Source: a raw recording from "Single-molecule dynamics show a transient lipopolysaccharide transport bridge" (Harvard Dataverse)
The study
The authors label one subunit at a time (LptA, B, C, D or E) of the machine that carries LPS from the inner to the outer membrane of bacteria (inferred to be live Escherichia coli) and film single molecules. Some recordings track movement, others time how long spots last; some strains express altered Lpt proteins or have LPS synthesis inhibited (LpxC inhibition).

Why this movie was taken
It is one of several recordings of labelled LptB (inferred from strain number), the cytoplasmic ATPase of the inner-membrane complex, in cells carrying an arabinose-inducible LptC-LptA fusion. Here the fusion is induced (arabinose concentration unknown); uninduced controls were also filmed. Grey spots are labelled LptB (tag and dye unknown). Cell outlines are not shown; only the side of each cell near the coverslip is lit. Nothing is added during filming. 150 frames, 0.10 s apart, 0 to 15.2 s, the start of a 41 s recording. The view is a spot-rich 30.7 µm crop, 0.080 µm per pixel, lightly smoothed, background-subtracted, fixed contrast, with no bleach or drift correction. Spots may vanish by bleaching, blinking or leaving the lit zone; some may be dye on the glass. Brightness and spot counts cannot be compared between movies.

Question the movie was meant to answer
How do individual LptB molecules behave over seconds when the LptC-LptA fusion is induced, and does this differ from uninduced cells?

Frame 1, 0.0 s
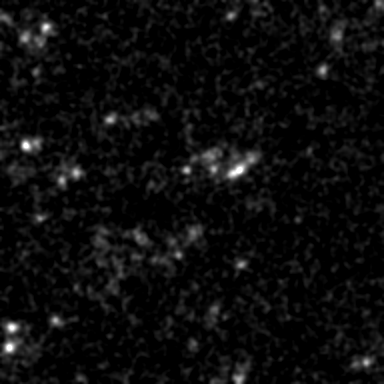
LptB is the cytoplasmic motor of the LPS export machine. From other work, two LptB subunits sit beneath LptF and LptG in the inner membrane, and their ATP-driven cycle pushes LPS out of the bilayer and onto LptC. LPS then crosses the periplasm along a bridge of LptA to LptD and LptE in the outer membrane. LptB never touches that bridge directly, so its motion reports on whatever its complex is attached to: a complex joined through LptA to the slow-moving outer membrane should stay put, whereas an unbridged one should wander in the inner membrane, and LptB free in the cytoplasm should move too fast to form a sharp spot. The induced LptC-LptA fusion tests whether tying the first bridge subunit to the complex changes how long LptB is held.

At the start, LptB appears in at least two forms. Several compact spots, some in close pairs or small clusters that probably share a cell, fit molecules that barely move during one exposure. Fainter, spread-out patches, such as those across the middle of the close-up, could be mobile LptB, several overlapping molecules or out-of-focus signal. The brightest, elongated spot probably holds more than one label. A single frame cannot show who is bridged; persistence and movement must decide that.

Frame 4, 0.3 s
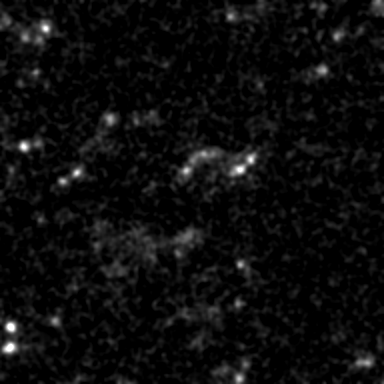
LptB is behaving as two populations that separate within a few tenths of a second. Compact spots, including the close pairs near the edge of the field, keep their positions from exposure to exposure, as expected if their complexes are held by a bridge to the outer membrane. But 0.3 s is short, and dye on the glass would look the same, so holding is not yet shown.

In the middle of the field, the faint signal redistributes every 0.1 s without settling, which supports mobile LptB over fixed out-of-focus light. Typical inner-membrane proteins move only about 0.2–0.3 µm per exposure, so haze this broad probably combines several wandering complexes, perhaps with free cytoplasmic LptB.

In the bright cluster, one compact spot is lost by 0.1 s while a diffuse patch beside the brightest spot sharpens into a neighbour. That could be a molecule slowing, but blinking or overlapping emitters explain it equally well.

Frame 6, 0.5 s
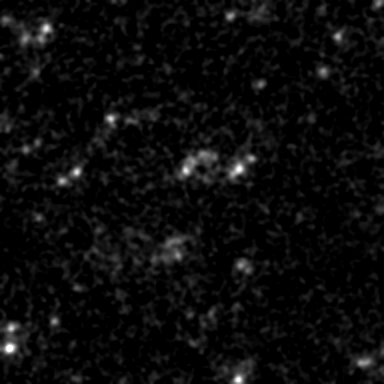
Held LptB keeps its place while mobile LptB keeps rearranging. The close pairs near the edge of the field stay put, yet two of their members dim sharply without travelling: the brighter spot of the edge row's pair falls to a faint remnant by 0.5 s, and the upper spot of the lowest pair drops at 0.4 s and stays dim. Losing light in place fits a label bleaching or blinking better than a complex drifting away; the remaining light could be a second label, since each complex holds two LptB subunits, but that is a guess.

Beside the bright cluster, the LptB signal keeps an arc about 3 µm long while the bright points along it shift. That is a cell-sized length, so several complexes are probably moving within one cell's membrane, with one spot at the arc's end dimming and recovering in place.

The central haze is now brightest in a patch nearly 3 µm across, but its total signal is only about a tenth lower than at 0.3 s. Its LptB has therefore mostly changed place, with little loss to bleaching. Elsewhere, a faint spot sharpens without moving: capture or blinking.

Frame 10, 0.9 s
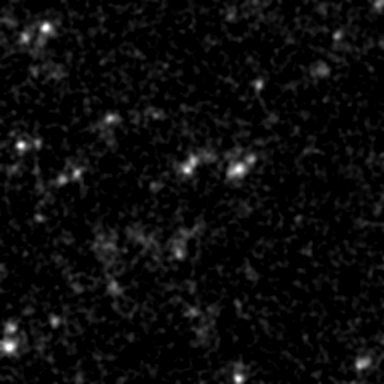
Some LptB now stays put within a cell-sized area where other LptB keeps moving, which is better evidence for two states than isolated spots were. Inside the shifting central haze, one compact spot holds its place from 0.5 to 0.9 s. The arc's end spot also persists, while signal on its far side redistributes and fades. Bridging to the outer membrane is a likely restraint, but the movie does not show the bridge.

Near the edge, one member of a faint pair shifts about 0.4 µm by 0.7 s, then stays and brightens. This could be a wandering complex being captured, or a second label lighting nearby. A compact spot across the field blurs at 0.9 s; release is possible, but one frame is not enough.

Below the bright cluster, a spot dims in place and is lost by 0.9 s, suggesting bleaching or blinking. The lowest pair's upper spot brightens again at 0.7 s, so its earlier dimming favours blinking over permanent bleaching.

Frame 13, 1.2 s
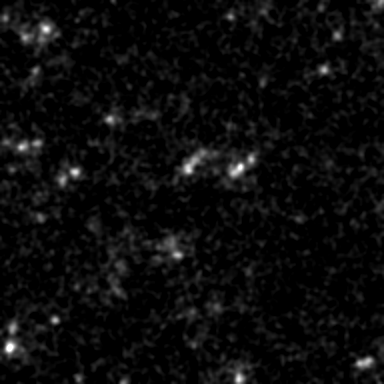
Held and mobile LptB now appear together in a second probable cell. Beside a compact spot that keeps its place above and to one side of the bright arc, faint LptB signal stretches into a band roughly 2 µm long at 1.0 s, then rearranges and fades. In the arc itself, the end spot stays fixed while its neighbour gives way to a changing band. This fits one restrained complex with others roaming the same inner membrane, though overlapping labels could contribute.

The held spot in the central haze smears into a streak at 1.1 s, then is compact again in almost the same place. A passing mobile molecule, or brief motion on a loose tether, could explain this; lasting release does not.

The spot that blurred at 0.9 s sharpens again within about 0.3 µm, so my suggestion of release is weakened. Another spot, nearer the bright cluster, drops abruptly to a faint remnant by 1.0 s: bleaching, blinking or departure are all possible.

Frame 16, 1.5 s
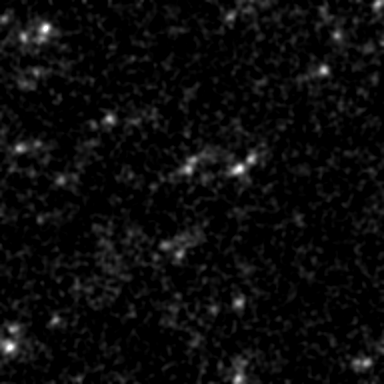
Roaming LptB may be supplying newly held molecules, though captures remain candidates. In the central haze, a diffuse patch at 1.2 s tightens by 1.3 s into a second compact spot, about 1.2 µm from the held one. It stays within roughly 0.2 µm through 1.5 s, dimming, while the older spot keeps its place and the fainter signal around both keeps rearranging. A complex joining a bridge could slow this way, but overlapping labels could look similar. Below the haze, another spot emerges faintly at 1.3 s and is sharp and stationary at 1.4–1.5 s; capture or a blinking label recovering would fit.

By contrast, a spot beside the upper held molecule lasts only one exposure, too briefly to count as binding. The arc's end spot dims at 1.3 s and recovers in place, arguing against lasting release. In the close pair below the edge row, the brighter member drops to a faint remnant by 1.4–1.5 s without visible travel, favouring bleaching or blinking over departure.

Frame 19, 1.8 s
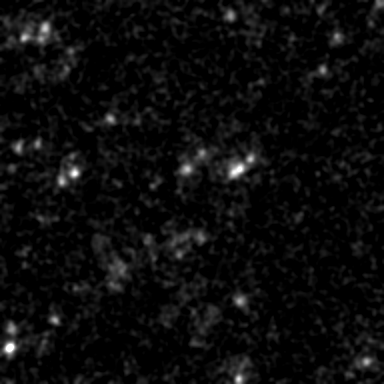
Most roaming LptB stays unsettled, and last interval's candidate capture in the central haze looks short-lived at best. Of its two compact spots, one spreads into a changing band by 1.6–1.7 s and is not recognisable at 1.8 s. The other stays in place, though faint. The dispersing one could be a complex slipping off a weak or failed bridge, or just several mobile labels that briefly overlapped.

In the bright arc, the end spot dims at 1.6 s but recovers in place, while LptB beside it spreads into a diffuse patch and then yields a compact neighbour at 1.8 s. This repeats the pattern of a restrained complex with others roaming beside it.

In the close pair below the edge row, the member that faded by 1.4–1.5 s reappears at 1.7 s and is bright at 1.8 s, in nearly the same place. That favours reversible blinking over permanent bleaching, although another LptB arriving there is possible. Disappearance alone therefore cannot be read as release.

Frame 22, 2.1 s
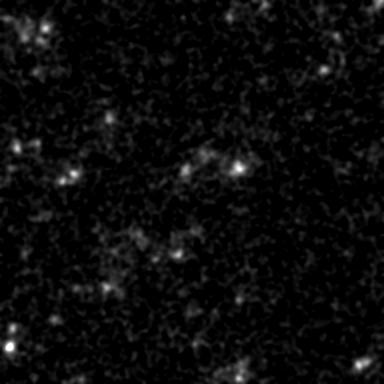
Restrained and roaming LptB continue to share cell-sized areas, and the roaming pool produces another capture candidate. At the lower end of the central haze, signal spread over a couple of micrometres at 1.8–1.9 s gives way to a compact spot at 2.0 s, still in place at 2.1 s. A wandering complex joining a bridge could do this, but so could a label recovering, and the previous candidate there lasted only briefly.

The faint held molecule elsewhere in the haze sharpens by 1.9 s and stays within about 0.2 µm, so its earlier faintness need not mean loosening. In the arc, the end spot again holds while its compact neighbour dissolves into changing, diffuse signal, which argues against that neighbour being stably bridged.

Beside the brightest spot, a companion disappears by 2.0 s without a visible track. Below the haze, another spot drops sharply at 1.9 s, nearly vanishes, then returns weakly in place: blinking fits better than release.

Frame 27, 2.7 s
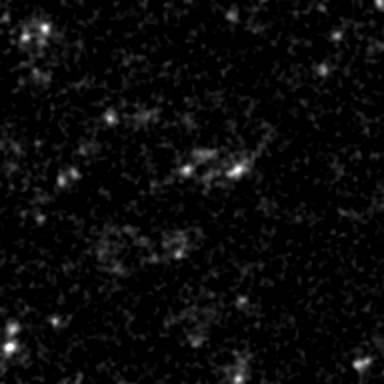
Last interval's capture candidate at the lower end of the central haze did not hold: this LptB spreads into diffuse signal by 2.2 s and cannot be recognised at 2.3 s. A stable bridge should last longer, so this was either a failed encounter or roaming labels that briefly overlapped. The older held molecule nearby keeps its place through 2.7 s, even as a second compact spot appears about 1.2 µm away for one exposure at 2.4 s. Mobile LptB thus often comes near a restrained molecule without staying.

In the edge row, one LptB belongs to neither class. It has crept about 0.65 µm in one direction since the start, away from a partner that stayed within 0.1 µm, and fades to a faint remnant at 2.7 s. This is far slower than the haze, so it could be a complex on a loose tether or one dragging part of a bridge; its loss could be bleaching, blinking or release.

The arc repeats the first contrast: its end spot holds while its neighbour splits, gathers and spreads again. Beside the upper held spot, a faint band appears at 2.6–2.7 s, probably roaming complexes in the same cell. Below the haze, the spot that nearly vanished at 1.9 s is clearer in place by 2.6 s, strengthening the case for blinking.

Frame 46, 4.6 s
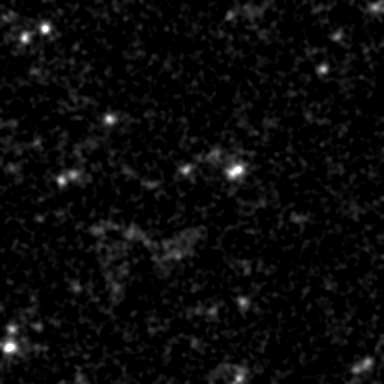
Held LptB is now separating clearly from roaming LptB. Several compact molecules, including the arc's end spot and the upper held spot, have stayed within about 0.2 µm for the whole 4.6 s. A typical free inner-membrane complex would wander about a micrometre in that time, so chance lingering is unlikely. Bridging fits where roaming LptB shares the cell, but dye on the glass remains possible for isolated spots.

Roaming LptB keeps refilling the same areas of the central haze without settling. Added up over these 4.6 s, the haze spans about 9 µm and forms at least four straight, rod-like bands 3–4.5 µm long, as separate cells lying side by side and end to end would. The held molecule there persists through 4.6 s, although crowded roaming signal makes it hard to pick out in the last exposure. Beside the upper held spot, the roaming band fades by 4.0 s while the spot remains.

Near the lowest pair, a compact spot held since the start vanishes at 4.0 s. A fainter one about 1.4 µm away is already visible at 3.4 s and again at 3.9 s, so these are two different molecules; the second fades by 4.9 s or earlier. In the upper edge cluster, a third held spot is lost at 3.9–4.0 s, and a neighbour nearly doubles in brightness in place at 3.8 s, as a second label lighting or arriving there would do.

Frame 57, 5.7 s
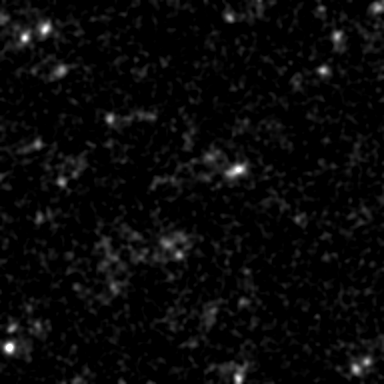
A long-held LptB is lost here while its roaming neighbours stay. The arc's end spot is held to 5.2 s, then drops to background within a single exposure and stays absent from 5.3 to 5.7 s, even though diffuse LptB still shifts between its former place and the brightest spot. Earlier dips at this site were shallow and recovered quickly; this one is complete. A complex losing its bridge would rejoin the roaming pool this way, but no track leads away from the site, so bleaching or a longer dark state fits equally well.

In the central haze, the older held molecule stays in place to 5.7 s with little change in brightness. Its poor visibility at 4.6 s was therefore masking by roaming LptB and not release. The LptB around it keeps rearranging without settling.

Beside the upper held spot, the roaming band returns from 5.3 s and reaches about 3.5 µm away by 5.7 s, a cell-sized stretch. The spot stays put, which strengthens the case for restrained and mobile complexes sharing one cell.

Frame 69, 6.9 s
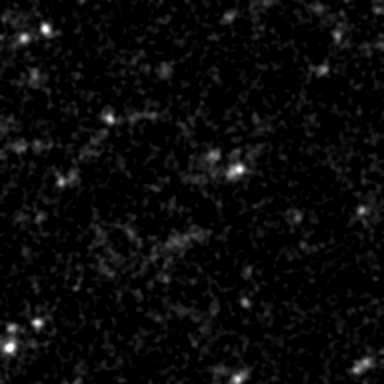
The long-held LptB in the central haze is lost while the roaming LptB around it remains. Its spot keeps its place and brightness to 6.6 s apart from one dim exposure at 6.5 s, then falls to background at 6.7–6.8 s. Surrounding signal gathers instead into changing bands. Loss of the bridge would return the complex to the roaming pool, but no track is visible. An abrupt loss after a long steady signal is also just how a single label bleaches.

Near the lowest edge pair, the opposite happens: LptB appears by 5.8 s and brightens in two steps, first to about half its final level, then doubling at 6.6 s with a shift of about 0.2 µm. A second label joining a first one about 0.2 µm away explains this better than one complex settling. A faint spot also sat at this site at 4.0–4.5 s. A site that LptB binds repeatedly would behave like this, and so would blinking labels; it remains a capture candidate, held about a second so far.

Roaming LptB from the brightest spot spans roughly 4–6 µm at 6.3 and 6.7 s, longer than the earlier arc, and probably covers more than one cell. The upper held spot persists beside its fluctuating band.

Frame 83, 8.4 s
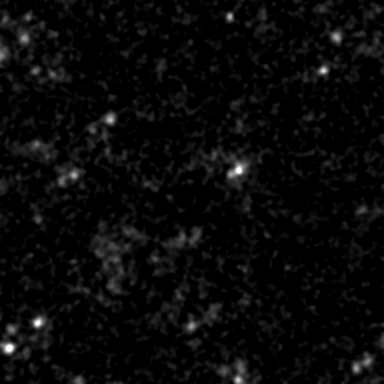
Roaming LptB is dominating the central haze, and the long-held molecule lost there has not returned. Its signal briefly joins into one band at 7.4 s, splits into two lobes by 7.7 s and keeps shifting to 8.4 s; a compact spot below one lobe at 7.8–7.9 s lasts only two exposures. The absence since 6.7 s makes a brief blink less likely, but cannot separate release from bleaching.

The capture candidate near the lowest edge pair stays in place to 8.4 s, now about 2.5 s, as bridging would predict; recovered labels remain possible. Across the field, another LptB that appeared at 6.8 s holds its site for about 1.2 s, then drops by 8.0 s to a faint, unsteady remnant: a shorter candidate. Below the haze, one spot disappears by 7.7 s. A compact patch at 8.2 s and another spot at 8.4 s lie about 2 µm apart, too far for one typical membrane complex to travel in that time, so they are probably different molecules.

In the upper edge pair, one member held since the start is lost at 7.8 s while its partner persists, after losing its extra brightness at about 7.0 s. The upper held spot also remains as the roaming band beside it fades.

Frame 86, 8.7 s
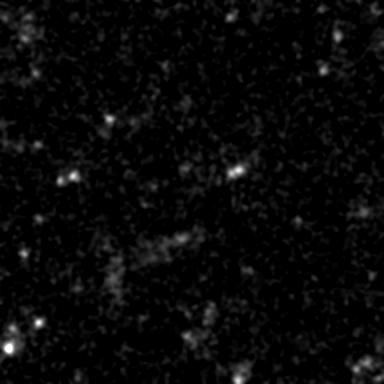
Roaming LptB is filling several neighbouring cells without settling. The central haze reshuffles every 0.1 s: a patch gathers at one lobe's lower end at 8.5 s, then disperses, and by 8.7 s the signal forms two separate bands set at an angle, about 3–4 µm and 5–6 µm long. The longer one runs across two of the rod-shaped areas that the haze has filled again and again, so the bands of a single exposure do not each mark one cell; the mobile LptB there is shared among at least four. No lasting compact spot forms, so no new bridging is evident there.

Below the haze, the spot that was compact at 8.4 s dissolves by 8.5 s, and another appears about 0.8 µm away at 8.6–8.7 s. Mobile LptB could do this, but so could two different molecules.

The capture candidate near the lowest edge pair still holds at about 2.8 s, and the upper held spot stays put. Farther along that edge, a faint spot appears at 8.5 s and keeps its place to 8.7 s: capture or a recovering label, too brief to decide.

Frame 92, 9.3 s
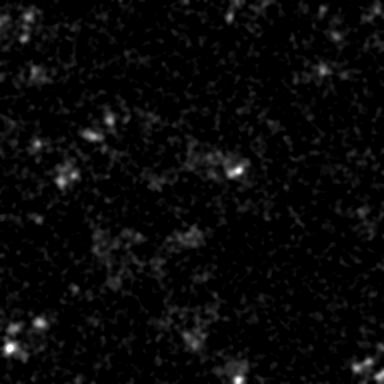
LptB beside the upper held molecule gives another capture candidate, but a loosely restrained one. A faint spot appears about 2 µm from that molecule at 8.8 s, brightens and tightens by 9.1 s, then smears into a streak by 9.3 s. It shifts by up to roughly 0.5 µm between exposures, more than its neighbour does. It lies on a different faint band of roaming LptB, so probably in another cell. This fits a complex that slows or is briefly confined without being firmly bridged; a label recovering while moving could look the same. The roaming band on the held molecule's other side fades by 9.3 s.

In the upper edge cluster, another LptB has emerged about 1.5 µm from the place of the member lost at 7.8 s. Visible from about 8.2 s, it keeps its position and brightens through 9.3 s: a firmer capture candidate, or a recovering label.

Roaming LptB also spreads up to about 3.5 µm from the brightest spot at 9.2–9.3 s, while the end spot lost earlier has not returned. In the central haze, the two bands merge and break into dim patches inside the same cell-shaped areas. The candidate near the lowest edge pair holds at about 3.4 s; the faint spot farther along that edge is lost by 8.9 s, arguing against lasting capture.

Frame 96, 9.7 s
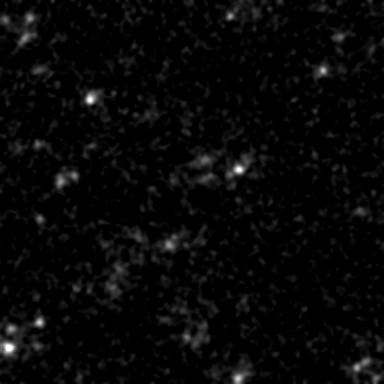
A long-held LptB is lost here. The upper held molecule, steady in brightness and position since the start, falls to background between 9.3 and 9.4 s and its site stays empty to 9.7 s. Release is possible, but no continuous track leads away, so bleaching of a single label or a dark state fits as well.

The loosely restrained LptB beside it is no longer there by 9.4 s. A compact spot appears about 0.9 µm away, stays through 9.5 s, vanishes at 9.6 s, and is followed at 9.7 s by a bright spot nearly 2 µm farther on. Such steps are too long for a typical membrane complex, and both later stops lie outside every area that roaming LptB has filled, so outside any cell it outlines. Loose dye or label touching the glass explains them better than bridging or a freed complex; whether the earlier spot was the same object cannot be told.

In the central haze, a compact patch appears at 9.5 and 9.7 s in almost the same place but not at 9.6 s, too intermittent to call capture. The candidate near the lowest edge pair still holds, now about 3.8 s, and the newer one in the upper edge cluster also keeps its place.

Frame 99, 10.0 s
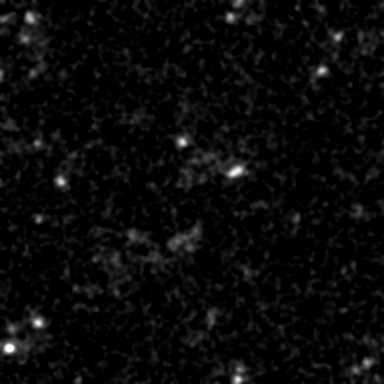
The roaming LptB in the central haze still fills the same neighbouring cells. The compact patch of 9.7 s has dissolved by 9.8 s, so it was not a lasting capture. In its place, two angled bands roughly 4 µm long persist, while shifting, through 9.9 s, and the second is still recognisable at 10.0 s. This layout keeps returning because the LptB is confined to the cells, while its arrangement inside them is never kept.

The bright LptB that appeared at 9.7 s moves about 0.5 µm and blurs at 9.8 s, then is gone at 9.9 s. A compact spot at 10.0 s, beside the roaming band near the brightest spot, lies some 8 µm away, so it must be a different molecule. Such brief visits fit loose dye or passing label better than bridging.

In a close pair across the field, one member that had flickered since the start is lost by 9.8 s while its partner stays. The candidate near the lowest edge pair still holds, now about 4.1 s, and the one in the upper edge cluster has reached nearly 2 s without shifting.

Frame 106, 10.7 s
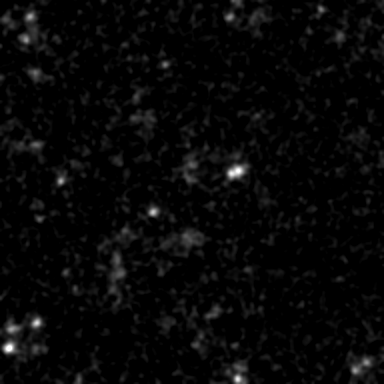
A long-held LptB is lost and two others make short stops without durable capture. Across the field, a spot steady since the start at the end of a faint roaming band drops to background between 10.1 and 10.2 s, with no track leading away; release or bleaching would both look like this. The compact molecule beside the roaming band near the brightest spot brightens to 10.2 s, dims at 10.4 s and is lost by 10.5 s, never shifting more than about 0.2 µm. Staying put for about half a second suggests brief restraint, so I was too quick to group it with the shortest visitors; glass-bound dye would look the same.

Another spot emerges above the central haze at 10.5 s and sharpens by 10.7 s, wandering up to about 0.4 µm. It lies roughly 6 µm from the lost one and outside the areas that roaming LptB fills, so label on the glass is the likelier reading.

The brightest spot resolves into two lobes about 0.5 µm apart at 10.5 and 10.7 s, supporting at least two restrained labels there. In the haze, roaming LptB briefly joins into one band at 10.4 s, then re-forms two, as mobile LptB in neighbouring cells would. The candidate near the lowest edge pair still holds, now about 4.8 s.

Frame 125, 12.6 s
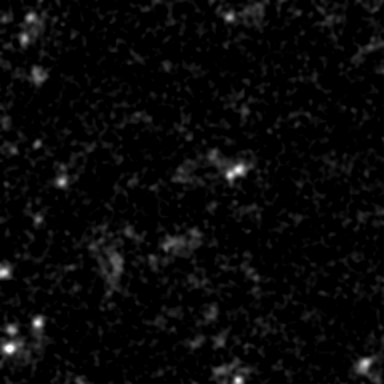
Restrained LptB outlasts its roaming neighbours again. The candidate near the lowest edge pair still holds, now about 6.7 s, long beyond a chance pause by a free membrane complex and consistent with a bridge; recovered labels or glass-bound dye remain possible. The newer one in the upper edge cluster also holds, for over 4 s. Across the field, another LptB held since the start flickers and is lost by 11.2 s.

At the brightest spot, one lobe dims at 11.0 s, recovers by 12.0 s and is distinct again at 12.6 s, while its partner stays bright. Independent dimming in place supports at least two held labels there, with blinking more likely than release.

The spot that sharpened above the central haze is gone by 11.0 s, so it was not lastingly captured. Another then appears over 3 µm away and is lost by 11.3 s; that is too far for a typical membrane complex.

In the haze, roaming LptB merges, separates, joins again at 12.3 s and splits by 12.6 s, always within the same cell-shaped areas. A bright edge spot at 12.6 s is too new to call capture.

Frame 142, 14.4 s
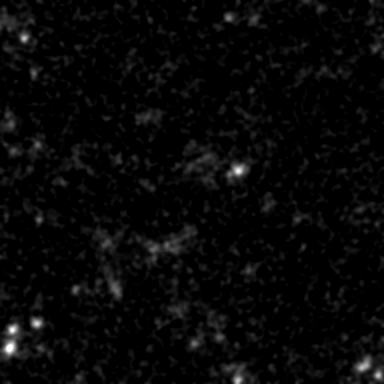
Two restrained LptB spots are lost almost together while a roaming molecule makes only a momentary stop. In the close pair across the field, the remaining member, steady since the start, falls to background at 13.0 s. In the upper edge cluster, the candidate that emerged about 8.2 s is lost at 12.9–13.0 s, after some 4.7 s in place. Neither leaves a track, so release and bleaching stay open for both.

In one lobe of the central haze, a bright compact spot appears at 13.3 s for a single exposure, far too short for durable bridging; a passing complex, loose dye or a blinking label would all fit. The haze keeps rearranging, yet by 14.4 s it again forms two angled bands, roughly 4 and 5–6 µm long, within the same neighbouring cells.

At the brightest spot, one lobe dims by 13.5 s, recovers strongly at 13.8 s and fades again by 14.1 s while its partner stays bright, as repeated blinking would produce. The bright edge spot of 12.6 s is gone by 13.0 s, so it was not lastingly captured. The candidate near the lowest edge pair still holds, now about 8.5 s, strengthening the case for restraint, though glass-bound dye would also persist.

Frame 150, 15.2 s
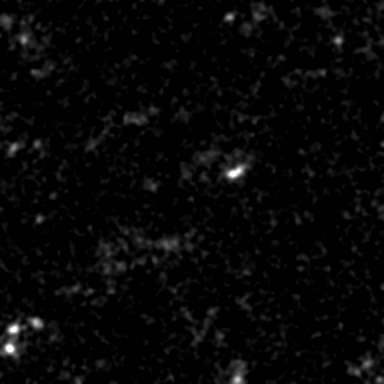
Restrained and roaming LptB still coexist at 15.2 s, with no durable new capture in the central haze. Roaming LptB there joins into a nearly continuous band at 14.8 s, splits by 15.1 s and partly rejoins at 15.2 s, as several mobile complexes in crowded neighbouring cells would do. One faint stationary spot has kept its place amid this haze since the start, so restraint has not ended there altogether.

At the brightest spot, the faded lobe recovers from 14.8 s and becomes the stronger one by 15.2 s. The upper spot of the lowest pair also brightens nearly twofold from 14.4 s and stays bright. Repeated recovery in place favours blinking by restrained labels over release and recapture. The candidate near the lowest edge pair dims at 14.8 s but returns, now about 9.3 s in place; bridging fits, as does glass-bound dye.

By contrast, a bright spot at the far corner weakens from 14.8 s into faint patches without a visible track: bleaching, blinking or release. Across the field, a spot at 15.1–15.2 s lights within about 0.3 µm of where a molecule held until 11 s. If it is the same label, a dark state can last nearly 4 s, so even a long absence need not mean release; a different molecule could also have arrived. Whether the fusion lengthens holding needs many such durations, corrected for bleaching and compared with uninduced cells.

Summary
LptB powers LPS extraction from beneath LptF and LptG. From other work, LptC and a bridge of LptA link this complex to LptD in the outer membrane (PMC8727689), and tying an inner-membrane protein to the outer membrane slows it strongly, as shown for TolA (PMC5852019), so bridged LptB should barely move. Throughout, compact spots kept their places to within about 0.1–0.2 µm while fainter LptB signal rearranged, losing its pattern within about 0.2–0.3 s. Added up over time, that signal fills rod-shaped areas like cells, at least four in the central haze. These look like restrained complexes and complexes roaming the inner membrane. One LptB in the edge row was intermediate, creeping about 0.65 µm in 2.4 s. About eleven spots held from the start were lost between 2 and 13 s, most within one or two exposures, including the arc's end spot at 5.3 s, the central haze spot at 6.7 s, the upper held spot at 9.4 s and the last member of a close pair at 13.0 s. No departing track was visible, so release and bleaching cannot be separated. Two candidate captures lasted: one near the lowest edge pair, from 5.8 s to the end, which brightened in two steps, and one in the upper edge cluster, from about 8.2 to 13.0 s. Several others dispersed within about half a second. The brightest spot and lowest pair lasted throughout, with parts dimming and recovering, probably by blinking.

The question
The movie answers it partly. With the fusion induced, LptB shows at least two behaviours: restrained for seconds, and mobile. The frames at 0.0, 1.5 and 5.7 s show held spots beside changing haze, 9.7 s shows the upper held molecule gone, and 15.2 s shows other spots remaining and the late candidate still held. This fits bridged and unbridged complexes, but the bridge is not visible. Some stationary spots are probably dye on the glass: in companion recordings with cell outlines, roughly one persistent spot in eight lies off the cells. Blinking and bleaching prevent reading spot lifetimes as binding times; at 15.2 s a spot lights again within 0.3 µm of one lost 4 s before. Whether induction changes behaviour is not answered, because no uninduced cells appear here. An uninduced recording of the same set also shows both stationary spots and cell-filling mobile signal, so their coexistence alone is no sign of the fusion; a comparison needs many tracks from both conditions, corrected for bleaching.

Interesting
First, much LptB still roams despite induction, clearly in the central haze to 15.2 s. Too few outer-membrane docking sites, or complexes that still contain ordinary LptC, could explain this. I am fairly sure of the mobility, not its cause. Varying arabinose and LptD levels while measuring the mobile fraction would test it.

Second, roaming LptB often gathers into a compact spot for under half a second, as at 1.3–1.5, 2.0–2.1 and, for a single exposure, 13.3 s. These could be failed bridging encounters, but overlapping labels or blinking are equally plausible, so confidence is low. Some brief visitors, at 9.4–9.8 and 10.5–10.9 s, stopped outside any cell outlined by roaming LptB and are probably loose dye. Sparser labelling, faster filming and an LptA-binding mutant of LptC could separate these.

Third, the arc's end spot, the upper held spot and a few others sat at the ends of roaming bands (0.0, 1.5 and 5.7 s), which might suggest that bridges favour cell ends. Companion recordings with cell outlines do not support this: of eight held spots in simple, separate rods, only one lay within 0.64 µm of a pole, where about four in ten would by chance. The sample is small, so this stays open. Mapping many held LptB onto cell outlines, with labelled LptD, would test it.

